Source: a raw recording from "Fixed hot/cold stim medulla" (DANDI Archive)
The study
The authors image live larval zebrafish by two-photon microscopy while the water flowing past them is warmed and cooled, to ask how neurons of the medulla (hindbrain) represent hot and cold.

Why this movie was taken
It is one of many recordings; optical planes were imaged one after another, each during its own run of the same sequence of about 18 min, to sample neurons across depth. It was not selected for showing anything. Fish 88, 6 days post fertilisation, nac -/-, Elavl3-H2B:GCaMP6s; plane index 11, aimed at the medulla, possibly including neighbouring regions. One grey panel: each small spot is a neuronal nucleus, brighter when its neuron is active. The clip runs 0-1068 s in 171 frames, each a 6.3 s average (15 raw frames), so faster changes are blurred; 0.893 µm per pixel. No motion or bleaching correction; focus may drift; fine speckle is photon noise; orientation may be rotated or mirrored. Approximate temperatures: 24.6 °C at start; 18.5 by 77 s; 25.1 by 102 s; 30.7 by 161 s; 33.5 by 216 s; near 32 at 249-319 s; 18 at 413-498 s; 25 at 542-627 s; 32 at 659-733 s; 25 at 808-864 s; 18 at 921-971 s; 29 at 1007-1020 s; 25.2 by 1051 s; 30.0 at end.

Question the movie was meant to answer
Does the fluorescence of nuclei in this plane change with water temperature and, if so, which nuclei, when and in which direction?

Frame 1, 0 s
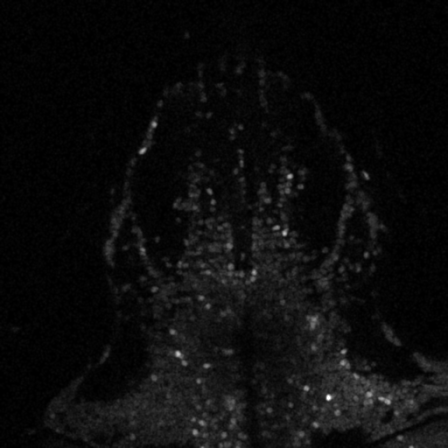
This is the hindbrain of a living 6-day-old zebrafish larva, with nearly all neurons carrying GCaMP6s in the nucleus. Packed cell bodies therefore appear as grainy sheets, while axon- and dendrite-rich neuropil stays dark, probably including the long dark territories flanking the medial nuclei in the tapering part. Paired neuron populations lie either side of a dark midline, with transverse rows of nuclei beside a slit that is probably ventricle. I read the narrow end as probably caudal medulla and the broad end as more rostral, though one plane cannot settle this.

In larval zebrafish, sensory neurons, notably trigeminal ones, detect water temperature and drive hindbrain circuits that adjust swimming. Spikes admit calcium, which brightens the nuclear sensor slowly, over seconds. The experiment will cool the water to about 18 °C and warm it above 30 °C, repeatedly, testing whether neurons follow heat, cold or the change itself.

At 24.6 °C, before the first cooling, most nuclei are dim and a scattered minority are bright, including an intense one in the broad end. These may be spontaneously active, or simply express more sensor; one frame cannot distinguish them. The uneven brightness between sides could reflect expression or a tilted plane, so each nucleus must be its own baseline.

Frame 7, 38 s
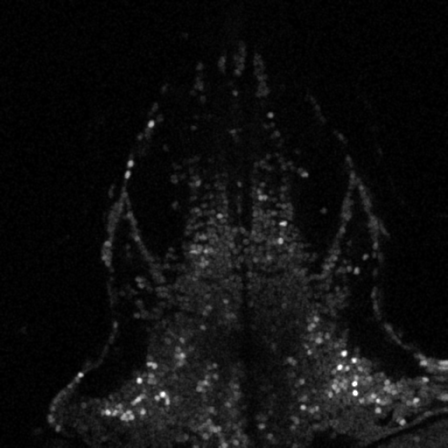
Neurons in the lateral parts of the broad end become active on both sides. From about 25 s, individual nuclei there brighten over two or three frames, and by 38 s a cluster stands out in each lateral wing. Because the medial rows and neuropil borders hold almost still over these frames, a calcium rise fits better than nuclei moving into focus. The slow climb suits sustained firing reported by GCaMP6s in the nucleus, and its appearance on both sides suggests shared input.

That input is probably early cooling. The water stays near 24.6 °C until about 26 s and then begins to fall, so the clusters form within two frames of cooling onset, before the water has lost 2 °C. Spontaneous or swim-related activity stays possible until the pattern recurs with later cooling.

The earlier part of the interval is different: between 0 and 6 s the tissue shifted in depth, narrowing the midline slit and bringing in other nuclei, with smaller shifts until about 19 s. The 0 s frame is therefore not a valid baseline, correcting my earlier suggestion.

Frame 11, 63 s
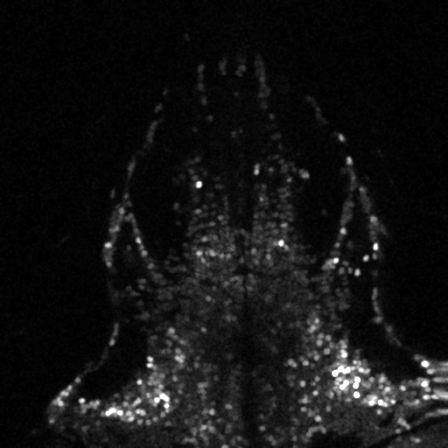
The population in the lateral wings of the broad end keeps building its activity, by recruitment as well as by stronger signals. Nuclei already bright at 38 s stay bright, dim neighbours join them at nearly every step, and by 63 s the wings on both sides are dense with bright nuclei. A rise held for about 25 s argues against one brief swim-related burst and suggests continuing shared drive, with nuclear GCaMP6s smoothing and prolonging it.

The water falls from about 23 to 20 °C meanwhile, so a graded cold response is plausible. It is not yet separable from a response to changing temperature.

Elsewhere the response is sparser: one medial nucleus lights up by 50 s and stays bright. By 57-63 s, nuclei in the inner lateral strands also brighten on both sides, including a cluster at one strand's broad-end tip, while several outer-strand nuclei nearer the narrow end fade on one side. The sampled depth shifts steadily from about 44 s and may contribute there. It poorly explains the wing response, which was already well under way by 44 s while depth was almost constant.

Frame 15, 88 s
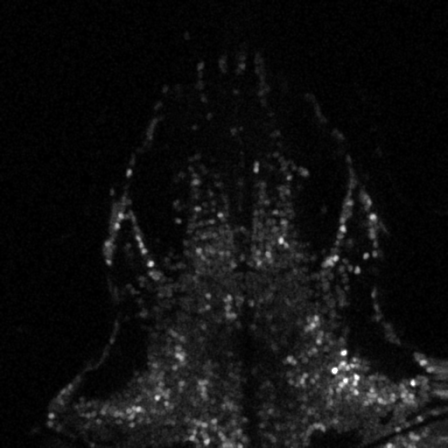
The neurons in both lateral wings reach peak activity near the coldest water, then quieten as rewarming begins. Recruitment and brightness build through 75 s, ease by 82 s and fall sharply by 88 s, leaving only scattered bright nuclei. The water was 18.5 °C by 77 s and 25.1 °C by 102 s, so this turn strengthens the case for a cold- or cooling-activated population. Firing has probably dropped abruptly, with calcium clearance and slow GCaMP6s unbinding setting the fading. One cycle cannot separate cold level from cooling rate, and a held cold step would help.

Recruitment also spreads beyond the wings. Inner-strand nuclei on both sides, including the tip cluster, about double in brightness by 75 s, and many medial-row nuclei near the slit brighten with them; all weaken by 88 s. These neurons join later than the wings, so they may need colder or longer drive. A more caudal medial nucleus fades by 75 s, before rewarming, and a small paramedian group stays bright at 88 s while its neighbours fade, perhaps outlasting the cold response or answering the warming. Broad dimming and shifted tissue at the broad edge at 88 s suggest that focus exaggerates some changes.

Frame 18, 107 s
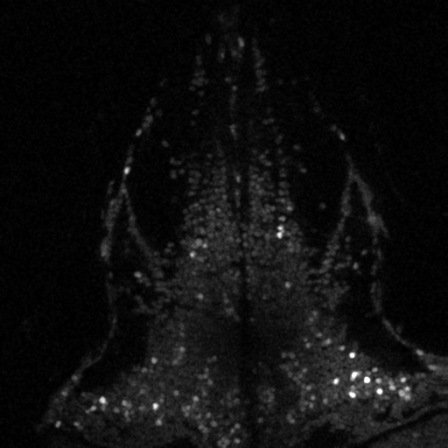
The lateral-wing neurons continue to lose their cold-period activity as the water returns to 25.1 °C by 102 s. Most signals in the dense wing clusters fall by 94 s, a decline consistent with reduced cold drive and slow GCaMP6s decay. A sparser set then stands out by 107 s, most strongly in one wing with fewer bright nuclei opposite. These may be warming- or rebound-activated neurons.

The sampled depth shifts too, however: by 107 s the midline slit has narrowed, medial rows extend farther toward the narrow end, and tissue at the broad edge has disappeared. Some new nuclei may simply have entered focus, and some of the dimming may be loss of focus. Drift could even follow water temperature, so matching the stimulus alone does not prove a neural response.

A medial nucleus near the slit stays bright throughout, arguing against uniform dimming, and a neighbour joins it by 107 s. The paramedian group I linked to warming fades while warming continues, weakening that reading.

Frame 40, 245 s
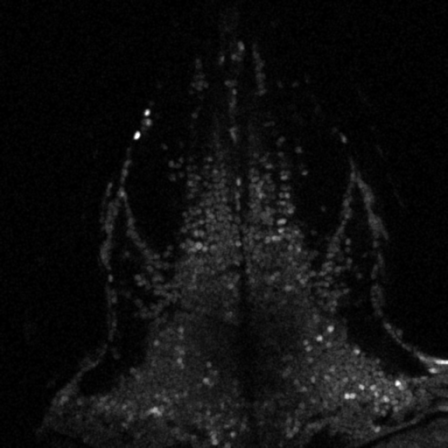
The hindbrain fires one brief, widespread burst in mild water, quietens as the water warms, then bursts again near the hottest point. At 126 s, while the water only slips from 25.1 to 24.0 °C, a transverse band of medial-row nuclei and many wing nuclei flash together, largely fading by 138 s. Outlines stay similar, so this is probably spontaneous or swim-related firing. The wings are nearly silent by about 180 s, and cooling from 30.7 to 28.6 °C (161-194 s) does not recruit them, so their drive probably needs a larger or faster fall, or cooler water.

From 214 s, peaking at 220 s near 33.8 °C, many nuclei fire together in the wings, in the medial rows (more strongly on one side) and beside the lateral strands. Most have faded by 245 s with the water still above 32 °C, so the burst does not simply encode temperature. It may accompany a heat-evoked bout, but behaviour is not shown. Depth shifts between 201 and 214 s but little up to the 220 s peak, so drift alone explains it poorly.

Better candidates for sustained warm responses are two nuclei near one strand's narrow end, dim to 151 s, bright from 163 s and, apart from about 214 s, through 245 s. A small group at one wing's caudomedial edge is active from about 132 s, before warming. Both need a second warming.

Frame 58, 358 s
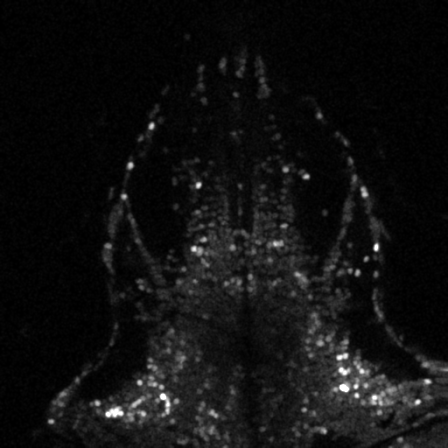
The lateral-wing neurons on both sides become active again as the second cooling begins at 319 s, so their cold-period response recurs. They are nearly silent at 320 s, at the end of the 32 °C hold. Scattered wing nuclei brighten by 327-339 s, with the water still near 29-31 °C. Depth has begun to shift too, but both wings already exceed their level at a similar depth near 25 s, so focus alone cannot explain this onset. By 358 s many are intense at about 26 °C, well before the recorded 18 °C at 413 s. This early rise suggests sensitivity to falling temperature, or a threshold well above 18 °C; the coming cold hold can separate these.

Between 339 and 358 s the narrow end, medial rows and lateral strands change together, meaning the depth shifted further. Nuclei newly bright in the strands and medial rows by 358 s are therefore less secure, although a few were already brightening at 339 s.

During the hold, a few nuclei in one wing flicker repeatedly, for example near 264 and 295 s, at constant temperature, probably spontaneous or behaviour-related. The strand pair stays bright through 320 s, supporting sustained warm drive; the caudomedial pair weakens by 339 s, but loss of the strand signal by 358 s may be focus.

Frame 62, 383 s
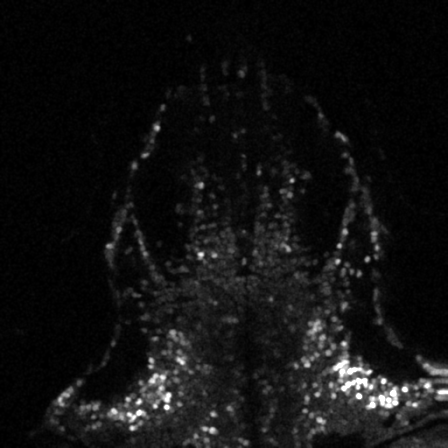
The lateral-wing neurons on both sides deepen their response as the second cooling probably continues towards the 18 °C recorded at 413 s. Nuclei already bright at 358 s mostly stay bright while dim neighbours join them at nearly every step. By 383 s one wing holds a dense, intense band extending laterally, with a weaker but similar build-up opposite. As in the first cooling, this progressive recruitment suggests a range of thresholds fed by shared cold-sensitive drive, with slow nuclear GCaMP6s adding to the build-up. Whether the drive follows cold level or falling temperature remains open until the cold hold.

Depth also keeps drifting: the narrow-end columns dim, medial rows rearrange and bright streaks of tissue enter at the broad edge. Fading medial nuclei near the slit and newly bright inner-strand nuclei therefore cannot be read securely as responses. Drift may also swap some wing nuclei, but the persistence of several bright ones favours real activity there.

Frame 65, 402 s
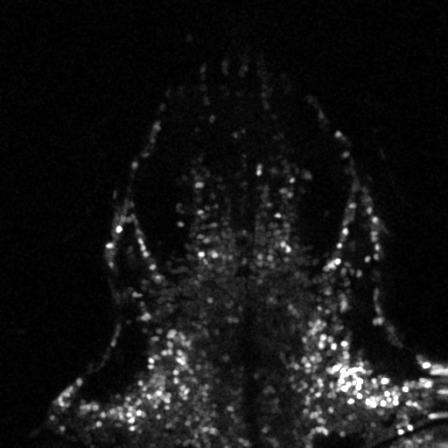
The lateral-wing neurons widen their cold-period response as the water nears the 18 °C recorded at 413 s. The intense band in the stronger wing persists, while nuclei on its medial and narrow-end flank, dim at 383 s, brighten by 396 s and stay bright at 402 s. Opposite, activity spreads medially across many moderately bright nuclei while some of the earlier brightest weaken, so the population is turning over as well as growing. Later-joining neurons probably need stronger or longer cold drive.

Recruitment now also reaches the medial rows on both sides, where scattered nuclei brighten, and the inner strands: a cluster at the broad-end tip of one strand builds over successive frames, and nuclei brighten along the other. Because outlines at the narrow end and along the strands barely move, these gains are more secure than the earlier ones, and probably cold-related. Tissue at the broad edge does change, mostly by 396 s, so fading paramedian nuclei there could reflect depth drift.

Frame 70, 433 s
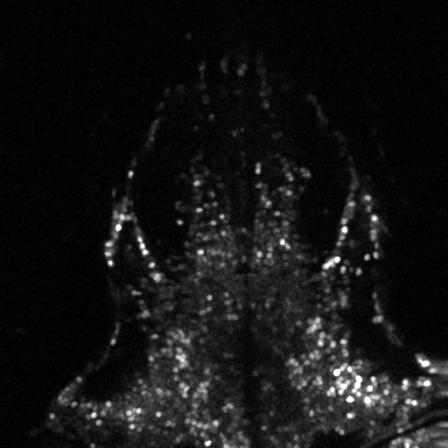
The lateral-wing neurons begin losing activity although the water stays at 18 °C. Their bright bands hold through 408 s, thin from about 415 s and keep weakening to 433 s. The stronger wing retains a core of intense nuclei, while the other fades to scattered moderate ones. This favours a mixed response: most cells probably respond to cooling itself or adapt to sustained cold, while a minority may encode cold level. Adaptation could arise in the sensory neurons or in the hindbrain circuit, and slow GCaMP6s decay would make it look gradual.

The inner strands run later. Their nuclei on both sides, including the cluster at one strand's broad-end tip, keep gaining through 415-427 s, after the wings have turned, and ease only slightly by 433 s; many medial-row nuclei also peak near 415 s. These neurons probably have colder thresholds, or receive the cold signal later, rather than simply sharing the wings' drive. Small groups beside the midline, mainly on the weaker wing's side, also brighten to about 421 s.

Depth begins to drift back meanwhile, so it may contribute to wing fading and these paramedian gains; steadier strand outlines make the late strand peak more secure.

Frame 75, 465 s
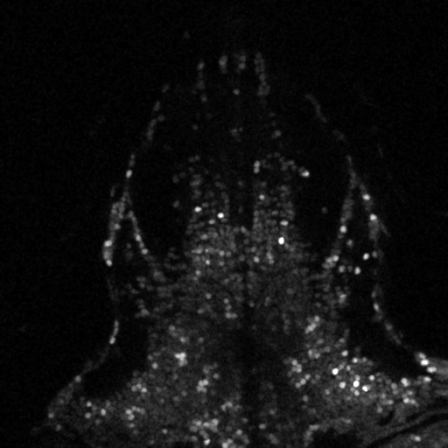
The hindbrain's cold-period response keeps waning while the water stays at 18 °C. The stronger wing's intense core holds to 440 s, thins mostly by 452 s, and by 465 s is down to a handful of bright nuclei; the opposite wing also fades. A decline lasting tens of seconds is probably longer than GCaMP6s decay alone would give, so firing itself probably adapts, through sensory adaptation, synaptic depression or growing inhibition.

The inner-strand nuclei now dim as well, including the tip cluster, which weakens my suggestion that they carry a sustained cold signal; they may simply adapt later. Better candidates are two nuclei between the strands beside the stronger wing, some paramedian groups, and a few medial-row nuclei. One of these medial nuclei intensifies by 452 s and stays bright as its neighbour fades, arguing against uniform bleaching or dimming.

Gradual changes in the medial rows and at the broad edge indicate continuing depth drift, so some losses may be focal.

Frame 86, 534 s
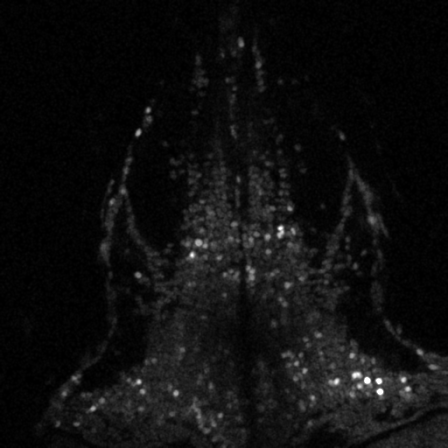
The lateral-wing neurons lose their remaining cold-period activity as the 18 °C hold ends and the water rewarms towards 25 °C. The stronger wing gains briefly at 477 s in constant cold, by less than a fifth and without the opposite wing, so its waning fluctuates but is not reversed. It then thins to a few intense nuclei by 503 s and is mostly dim by 515-521 s. Outlines hold fairly steady to about 509 s, so the fall up to then is consistent with adaptation and, from 498 s, withdrawn cold drive, plus GCaMP6s decay. The nuclei between the strands stay bright to 515 s, but they were about as bright at this depth in 24.6 °C water, so they do not show a sustained cold signal.

Groups beside the midline and at the stronger wing's medial border persist to about 509 s and weaken as rewarming proceeds, so some neurons outlast the wings' response.

By 534 s a compact set in the stronger wing is intense, with few counterparts opposite, recalling 107 s. A rebound or warming response is therefore plausible. However, from about 515 s the medial rows again extend towards the narrow end and the slit narrows, so a repeated depth shift, probably temperature-linked, could produce the same pattern. It also undermines the between-strand losses.

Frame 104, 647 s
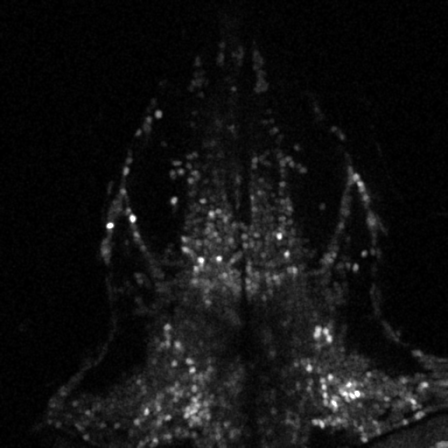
The hindbrain flashes briefly as warming to 25 °C ends, settles during the hold, then many neurons light up in the next warming. At 540 s a transverse band of medial-row nuclei and many wing nuclei brighten together and fade by 553 s, much as at 126 s. The compact wing set bright at 534 s weakens by 553 s, and wing activity is sparse by 628 s, fitting a transient rebound or warming-onset response. The medial band brightens again by 572 s and stays active to 628 s while outlines shift only slowly, suggesting tonic firing in mild water or release from cold-driven inhibition. The warm-candidate strand pair brightens by 553 s but falls to about a quarter by 591 s, so at 25 °C it signals warming only transiently; one nucleus in the opposite strand builds and holds.

A paramedian group brightens at 635 s. By 641-647 s, as the water passes 28-30 °C, dense clusters are intense in the medial parts of both wings, with bright nuclei in the lateral strands on one side and in the caudomedial group. However, the medial rows and between-strand nuclei rearrange in the same steps, so the sampled depth jumped. Heat drive, a burst like that at 220 s and nuclei entering focus cannot yet be separated; persistence through the 32 °C hold would help.

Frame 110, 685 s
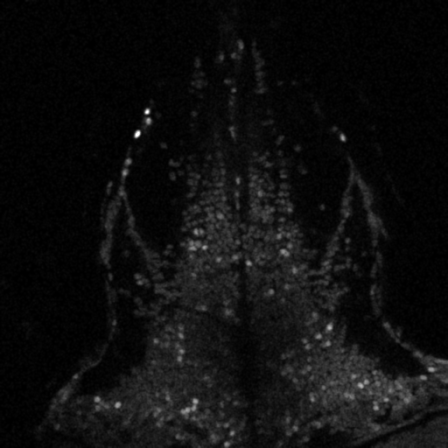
The wing neurons lose most of their activity as the water reaches and holds 32 °C, so the 647 s activation was largely transient. Dense clusters still bright at 653 s thin from 660 s and are sparse by 685 s, which fits a response to warming itself, adaptation, or a burst like that at 220 s. GCaMP6s decay would smooth any drop in firing. The group at one wing's caudomedial edge dims but lasts longer, with a brief partial recovery at 672 s, so it remains a modest warm candidate.

The clearest activity lasting into the hold is in the lateral strands. On one side, nuclei near the fork fade while others toward the narrow end brighten by 660 s; by 685 s the pair bright in the first 32 °C hold is intense again in the same place. Opposite, one nucleus emerges by 678 s. This recurrence supports sustained warm drive in that pair.

Medial rows and between-strand tissue keep rearranging almost to the end of the interval as depth settles back, so drift probably contributes to the wing losses and to which strand nuclei are sampled before the pair appears.

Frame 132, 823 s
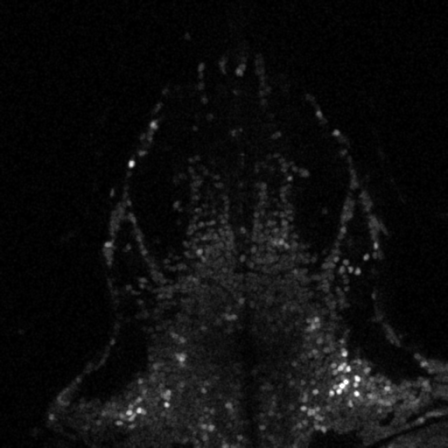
The lateral-wing neurons switch on as the water leaves 32 °C, apparently responding to cooling within a warm range. They stay mostly quiet through the hold, apart from a few nuclei. Clusters brighten in the weaker wing from about 754-760 s, with the water still near 30 °C, then in both wings by 779 s, and are intense by 798 s, near arrival at 25 °C (recorded by 808 s). By 823 s the weaker wing has faded while the stronger keeps a compact, intense medial cluster. This favours falling temperature as the drive, and my label "cold-period response" was too narrow. Adaptation plus slow GCaMP6s decay could explain the fading.

The two strand nuclei stay bright through the hold and to about 766 s, then dim by 779 s near 28 °C, strengthening the case for sustained warm drive. The caudomedial group also persists through the hold.

From about 754 s to 810 s the slit opens and the medial rows rearrange, so depth shifts throughout the cooling. The first weaker-wing nuclei brighten while that shift is still small, so they are the more secure. The between-strand nuclei now bright at 25 °C weaken a purely cold-level reading, but may have entered focus, as may some wing nuclei.

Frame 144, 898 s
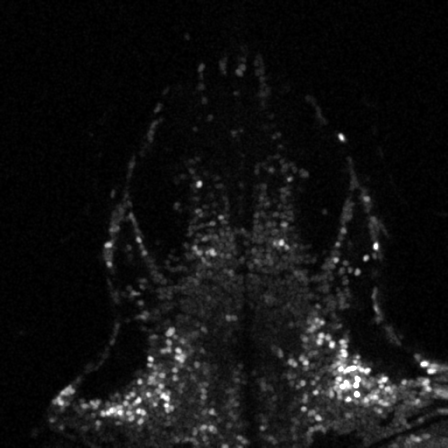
The lateral-wing neurons respond to cooling for a third time, after their earlier response fades at constant 25 °C. The stronger wing's medial cluster thins to a few nuclei by 848 s, consistent with adaptation plus GCaMP6s decay. After the water leaves 25 °C at 864 s, scattered nuclei brighten by 873 s; both wings are recruiting by 880 s near 23 °C and densely active by 898 s, before the recorded 18 °C at 921 s. Between 861 and 880 s the weaker wing's mean signal nearly doubles while depth barely changes, so this early rise is real activity. Shared drive from falling temperature explains it best, although thresholds below 25 °C could contribute.

Several medial-row nuclei also brighten from 873 s. Depth shifts more strongly from 886 to 898 s, so individual identities and the final gain are less certain.

The between-strand group dwindles to two clear nuclei and does not strengthen with cooling to 898 s, further weakening my cold-level reading. Nuclei at the caudomedial wing edge dim, then brighten with cooling, so my warm candidates there may not be warm-selective, or differently tuned neighbours intermix. One strand nucleus bright at 25 °C fades by 898 s, possibly through lost warm drive or focus.

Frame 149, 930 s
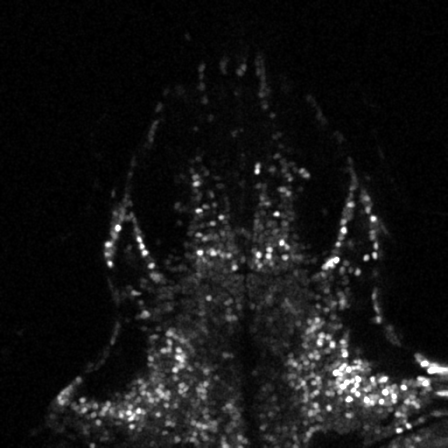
The hindbrain's response to cooling spreads from the lateral wings into the inner strands and medial rows as the water reaches 18 °C, recorded by 921 s. In the stronger wing, activity extends laterally through 924 s. Opposite, many moderately active nuclei appear medially while some of the brightest lateral ones weaken, so the population turns over.

Inner-strand nuclei on both sides brighten step by step, and the tip cluster beside the stronger wing builds from about 911 s to become intense by 930 s. Scattered medial-row nuclei join from 905-911 s, including a transverse set on both sides and a pair near the midline.

This wing-then-strand order recurs from the second cooling, and strand and narrow-end outlines barely move, so drift explains it poorly. Late-joining neurons probably need colder or longer drive, or receive it through slower circuits.

One outer-strand nucleus fades between 905 and 917 s, possibly inhibited by cold or simply ending spontaneous firing. The two between-strand nuclei change little, arguing against strong cold tuning there.

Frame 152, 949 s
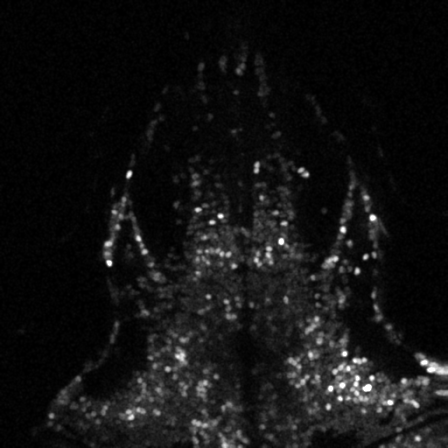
The hindbrain's cooling response wanes again although the water stays at 18 °C, repeating the decline of the second cold hold. The stronger wing's dense band thins stepwise from 936 s, leaving scattered intense nuclei by 949 s, while the opposite wing fades more evenly. This recurrence supports neurons that mainly signal cooling or adapt to cold, with slow GCaMP6s decay stretching the fall.

The inner-strand tip cluster fades almost alongside the wings this time, so its late recruitment does not make it a sustained cold signal. Parts of the transverse medial set also dim, yet one intense medial nucleus and the two between-strand nuclei persist, arguing against uniform dimming. Groups beside the midline and at the stronger wing's medial border become clearer, as in the earlier hold, perhaps through delayed recruitment.

One strand nucleus toward the narrow end flares at 949 s on the weaker wing's side, probably spontaneously. Strand outlines hold steady, but tissue at the broad edge shifts, so depth drift may contribute to the wing losses and paramedian gains.

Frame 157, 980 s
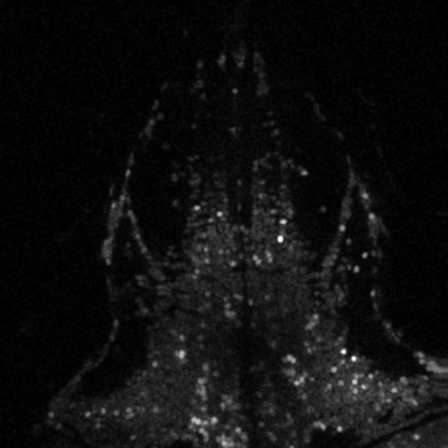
The lateral-wing neurons lose most of their remaining cold-period activity, first by adapting in constant cold and then as rewarming begins at 971 s. The weaker wing fades by 967 s. The stronger wing thins, yet several of its intense nuclei hold until then. They weaken at 974 s and more clearly by 980 s, with the water at only about 19 °C. The survivors may need cold held near 18 °C or may have been adapting anyway, and GCaMP6s decay would smooth any withdrawal.

The inner-strand tip cluster and much of the transverse medial set also fade. The intense medial nucleus persists and a close neighbour strengthens by 967 s, while paramedian groups stay bright, so some neurons outlast the cooling response. The two between-strand nuclei dim but remain visible.

The strand nucleus I called a flare at 949 s stays bright to about 967 s, so its firing was more sustained than I implied.

The sampled depth drifts steadily back through this interval, and the late dimming is widespread, so changing focus probably contributes to the losses, as may temperature-dependent fluorescence.

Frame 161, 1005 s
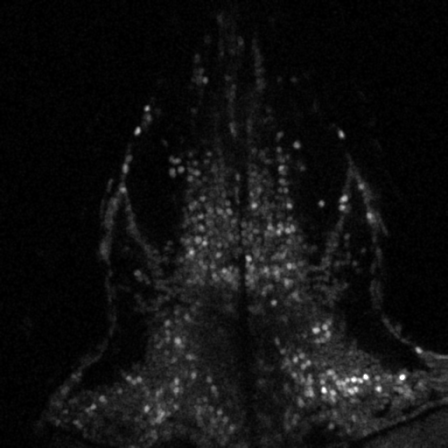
The hindbrain swaps its cooling activity for warming-period signals as the water climbs from 19 °C (980 s) to 28.9 °C (1007 s). The paramedian groups and remaining medial cold-period signals fade by 993-999 s. Meanwhile, strand nuclei toward the narrow end on the weaker wing's side brighten from 986 s and are intense by 993-999 s, and a few stronger-wing nuclei join into a compact set by 999 s, as at 107 and 534 s. A warming or rebound response is plausible for both. However, depth shifts strongly between 986 and 999 s, and different strand nuclei light up in turn, so some have probably just entered focus; it also makes the between-strand nuclei's fading hard to interpret.

At 1005 s, many neurons light up in one step across the medial rows, stronger wing and opposite strand, recalling 220 s. A small trio beside that strand lights up as it did then, so the same cells probably take part. Most of the depth shift is already over, and outlines at 999 and 1011 s match closely, so drift explains this burst poorly. Such synchrony in fast-warming water suggests a shared heat-evoked or swim-related burst, with any slight displacement at 1005 s perhaps due to movement.

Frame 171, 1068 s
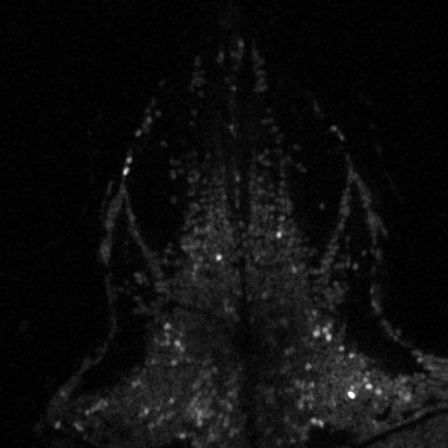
The hindbrain's widespread burst ends quickly, and brief cooling then recruits a more limited set. By 1018 s, with the water near 29 °C, the medial rows and wings have mostly fallen quiet, so the 1005 s activity did not track warmth. As the water cools to 25.2 °C by 1051 s, scattered nuclei brighten in the stronger wing and a small cluster appears opposite by 1049 s. This modest response fits a cooling drive.

The stronger wing's caudomedial group dims at 1018 s, then builds from 1024 s and stays intense through cooling, so I withdraw it as a warm-selective candidate. A transverse medial set also brightens from 1037 s, as in the 25 °C hold.

With rewarming to 30.0 °C, that set fades by 1068 s. Two isolated medial nuclei and an intense wing pair then occupy the positions they held at 1018 s. They may be warm-responsive, or recent warming may return the same depth to focus. The narrow-end strand pair falls to about half its 1011 s brightness at 25 °C rather than going dark, so its warm tuning looks graded or slow to fade.

